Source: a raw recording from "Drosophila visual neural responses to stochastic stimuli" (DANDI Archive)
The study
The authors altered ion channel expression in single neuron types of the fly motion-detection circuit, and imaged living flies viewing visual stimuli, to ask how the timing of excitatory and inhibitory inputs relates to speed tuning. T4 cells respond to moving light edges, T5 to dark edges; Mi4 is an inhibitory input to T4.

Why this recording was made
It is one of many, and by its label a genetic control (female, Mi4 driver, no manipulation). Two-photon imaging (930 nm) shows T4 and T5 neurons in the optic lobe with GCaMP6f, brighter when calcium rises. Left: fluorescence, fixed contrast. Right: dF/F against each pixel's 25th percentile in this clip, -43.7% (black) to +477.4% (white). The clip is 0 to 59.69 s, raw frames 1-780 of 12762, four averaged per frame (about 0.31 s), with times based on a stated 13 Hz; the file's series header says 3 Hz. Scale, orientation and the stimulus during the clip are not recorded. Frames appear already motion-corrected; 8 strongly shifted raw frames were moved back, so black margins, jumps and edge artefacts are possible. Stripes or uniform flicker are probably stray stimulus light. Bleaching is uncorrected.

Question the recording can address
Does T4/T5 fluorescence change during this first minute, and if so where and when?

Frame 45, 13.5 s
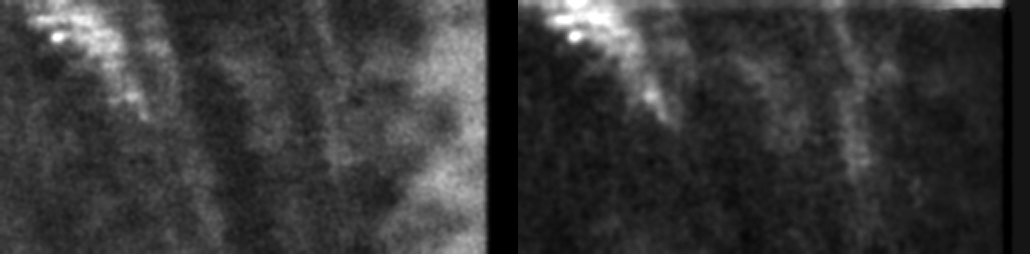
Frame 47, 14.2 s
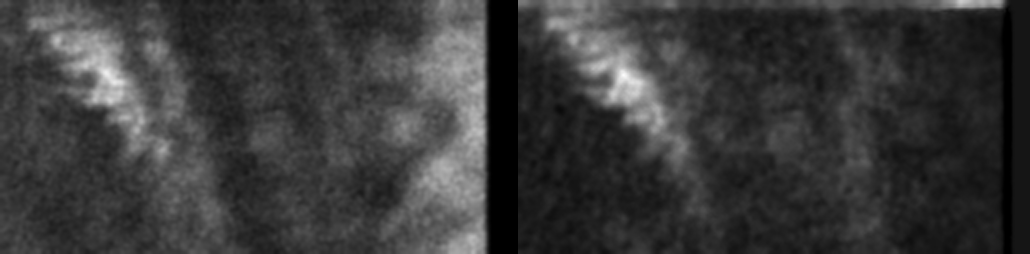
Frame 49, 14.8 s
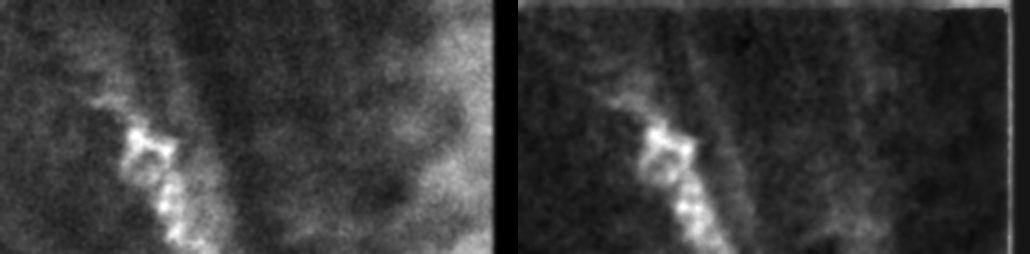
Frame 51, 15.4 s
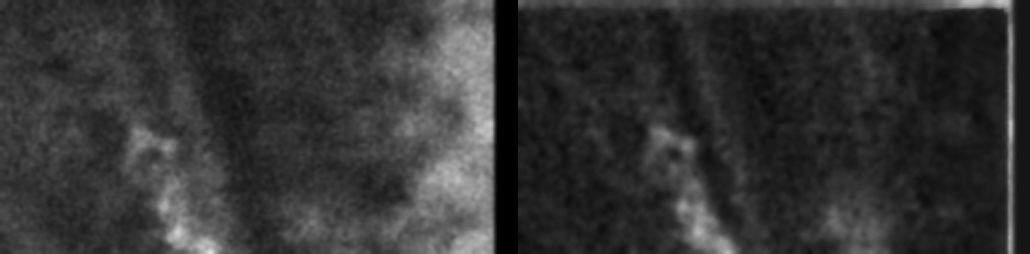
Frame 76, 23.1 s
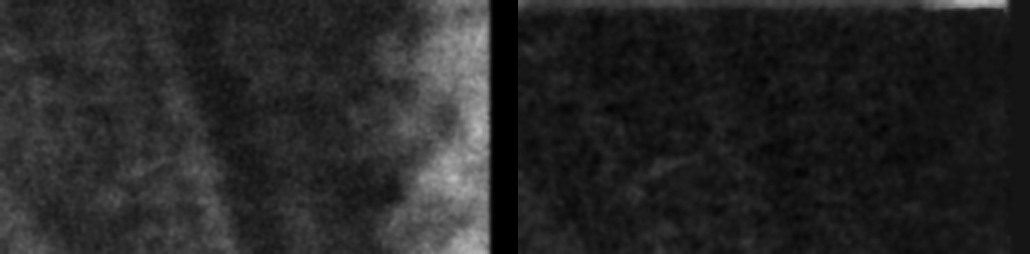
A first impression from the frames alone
Reversal of wave direction swaps which strip dominates, yet both strips are recruited in the same order in each wave. Frames: waves 1 and 2 run one way and are strongest in the strip beyond the band. Waves 3 and 4 run the other way and are strongest in the band. The weaker strip is not silent: at 32.0-32.6 s its loops fire strongly and follow the same direction as the band. Known: adjacent lobula plate layers hold T4/T5 terminals with opposite preferences. Inference: the strips may be such layers, and the co-activation is a sizeable response to motion the weaker strip does not prefer. Mixing of layers in the optical section or an oblique motion direction could also explain it. The ratio between strips would be a useful control value for the study, because null-direction inhibition should set it.

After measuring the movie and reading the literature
Neighbouring strips prefer opposite motion, yet both respond
In a fly's motion-sensing brain region, two side-by-side strips light up together in four passing waves; one strip is clearly brighter in the first wave and the other in the last two, which run the opposite way, while the second wave is shared.

T4 and T5 axons end in four lobula plate layers, each preferring one cardinal direction; this is established (PMC5582866). What cannot be tested here comes first: there is no stimulus log, no layer marker, and one sweep per condition, so the cause and the layer identity remain inferred.

Seen: four waves travel along two neighbouring strips, the first two down and the last two up, and in 4 of 4 both strips follow the same direction, although the faint band response in wave 1 gave no slope in a second fit. The swap in dominance holds in 3 of 4 waves. The outer strip leads in 13 of 13 row bins in wave 1, and in at most 2 of 13 in waves 3 and 4. Wave 2 is mixed: 11 of 13 in dF/F, but 7 of 13 in time-averaged raw fluorescence. So 'recruited in the same order' is right for direction along the strips, with no fixed delay between them.

Processing does not create the swap in waves 1, 3 and 4, which persists in raw fluorescence and in means. Averaging four raw frames, smoothing and taking peaks can inflate weak responses: quiet windows pass my earlier peak-over-valley test. Time-means do separate the weak strip in 11-12 of 13 bins, against 0-2 in quiet windows. Light spread could still supply much of it in waves 1 and 3, and axial blur is untested.

Opposite preference repeats in 2 independent flies, other4 and other6; a first test failed in one direction for other4. A third repeat, other3, is probably the same fly under another subject id (image r 0.85). Two of five movies showed no strip pair.

Fine texture suggests that the weak response uses the same terminals as the strong one: waves 1 and 3 match, and 2 and 4, mainly in other3. Several results oppose this: the main band fails for waves 1 and 3, two of four cross-session pairs do not match, and the pairing leaks off the strips. I treat it as a lead from one fly.

The proposed control value is not supported: the wave 1 ratio is 0.28 and 0.71 in what is probably one fly. The Mi4-blocked movie gave no strip pair, so nothing can be said about Mi4.

Layered opposite preference, retinotopic spread and measurable null-direction responses are in print (PMC5582866, PMC8769539, PMC13211874). The source paper's full text was not accessible. Nothing established here is new, apart from a caution that two recordings listed as different subjects probably share a fly.

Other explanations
1. Light spread from the brighter strip. Weak/strong 0.28, 0.69, 0.53, 0.48 against flank/strong 0.15-0.25, so it could supply about half or more of wave 1 and much of wave 3. Against it as sole cause: time-mean separation absent in quiet windows. Axial blur is untested. About 25% as the main cause.
2. Axons bound for the farther layer crossing the nearer one: predicts contamination mainly of one strip; both show weak signal. About 15%.
3. Oblique edge direction or position-dependent tuning: layers A/B are broadly tuned (PMC8769539). It could explain wave 2, whose band response is at the lower end. About 25% as a contributor; not testable on one axis of motion.
4. Drift, bleaching or travelling artefact: unlikely; opposite slopes at fixed strip positions, and strips seen in other flies.
5. Spontaneous waves: unlikely; events fall in similar windows in all movies, though other4 and other6 waves 1 and 2 come about 7-9 frames earlier than in main and timing is not identical.

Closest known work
Nearest: PMC5582866 (Haag 2017, opened): T4/T5 project by preferred direction into four layers, homogeneous within a layer, with DSI about 0.8 to gratings and edges. Same: opposite preference in layers. Differs: here held-out null/preferred ratios are 0.46-0.51 in main and 0.25-0.38 in other4/other6, from single sweeps with peak-of-two-frames, which inflates small responses, so not comparable.
PMC8769539 (Henning 2022, opened): GCaMP6f in T4/T5 terminals, ON/OFF edges, layers A-D, position-dependent tuning; has a known stimulus.
PMC13211874 (opened): measures T4/T5 null-direction responses and their suppression by C2/C3 (not Mi4).
PMC5047565 (opened): four adjacent layers as a topographic direction map.
Maisak 2013 is known here only as cited. Left as new: nothing established; the texture match is a lead.

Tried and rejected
Peak-over-valley count: rejected as evidence, since quiet windows pass it; replaced by time-means.
Strip ratio as a control value: not supported. Wave 1 weak/strong is 0.28 in main and 0.71 in other3, probably one fly.
Mi4 comparison: the Mi4>TNT movie (other5) gave no usable strip pair (r 0.00 and 0.26 against nulls of 0.24 and 0.20).
First held-out test on normalised indices: other4 r -0.02 (null 0.05) selecting on waves 1/3 but 0.84 selecting on 2/4; other3 r 0.22 and 0.21, at null. Rank test on responsive pixels: main 0.74 (null 0.62), other3 0.60 (0.41), other4 0.73, other6 0.67; but in other3 only 22% of outer-type pixels kept their sign.
Stimulus cycle: the 156-159-frame repeat (peak r 0.38-0.72 in six movies) compares only about the last 12 frames with frames 27-38, so a four-epoch cycle is a guess.
First texture test, without re-alignment: unclear in main.
Fixed strip-to-strip delay: not found.

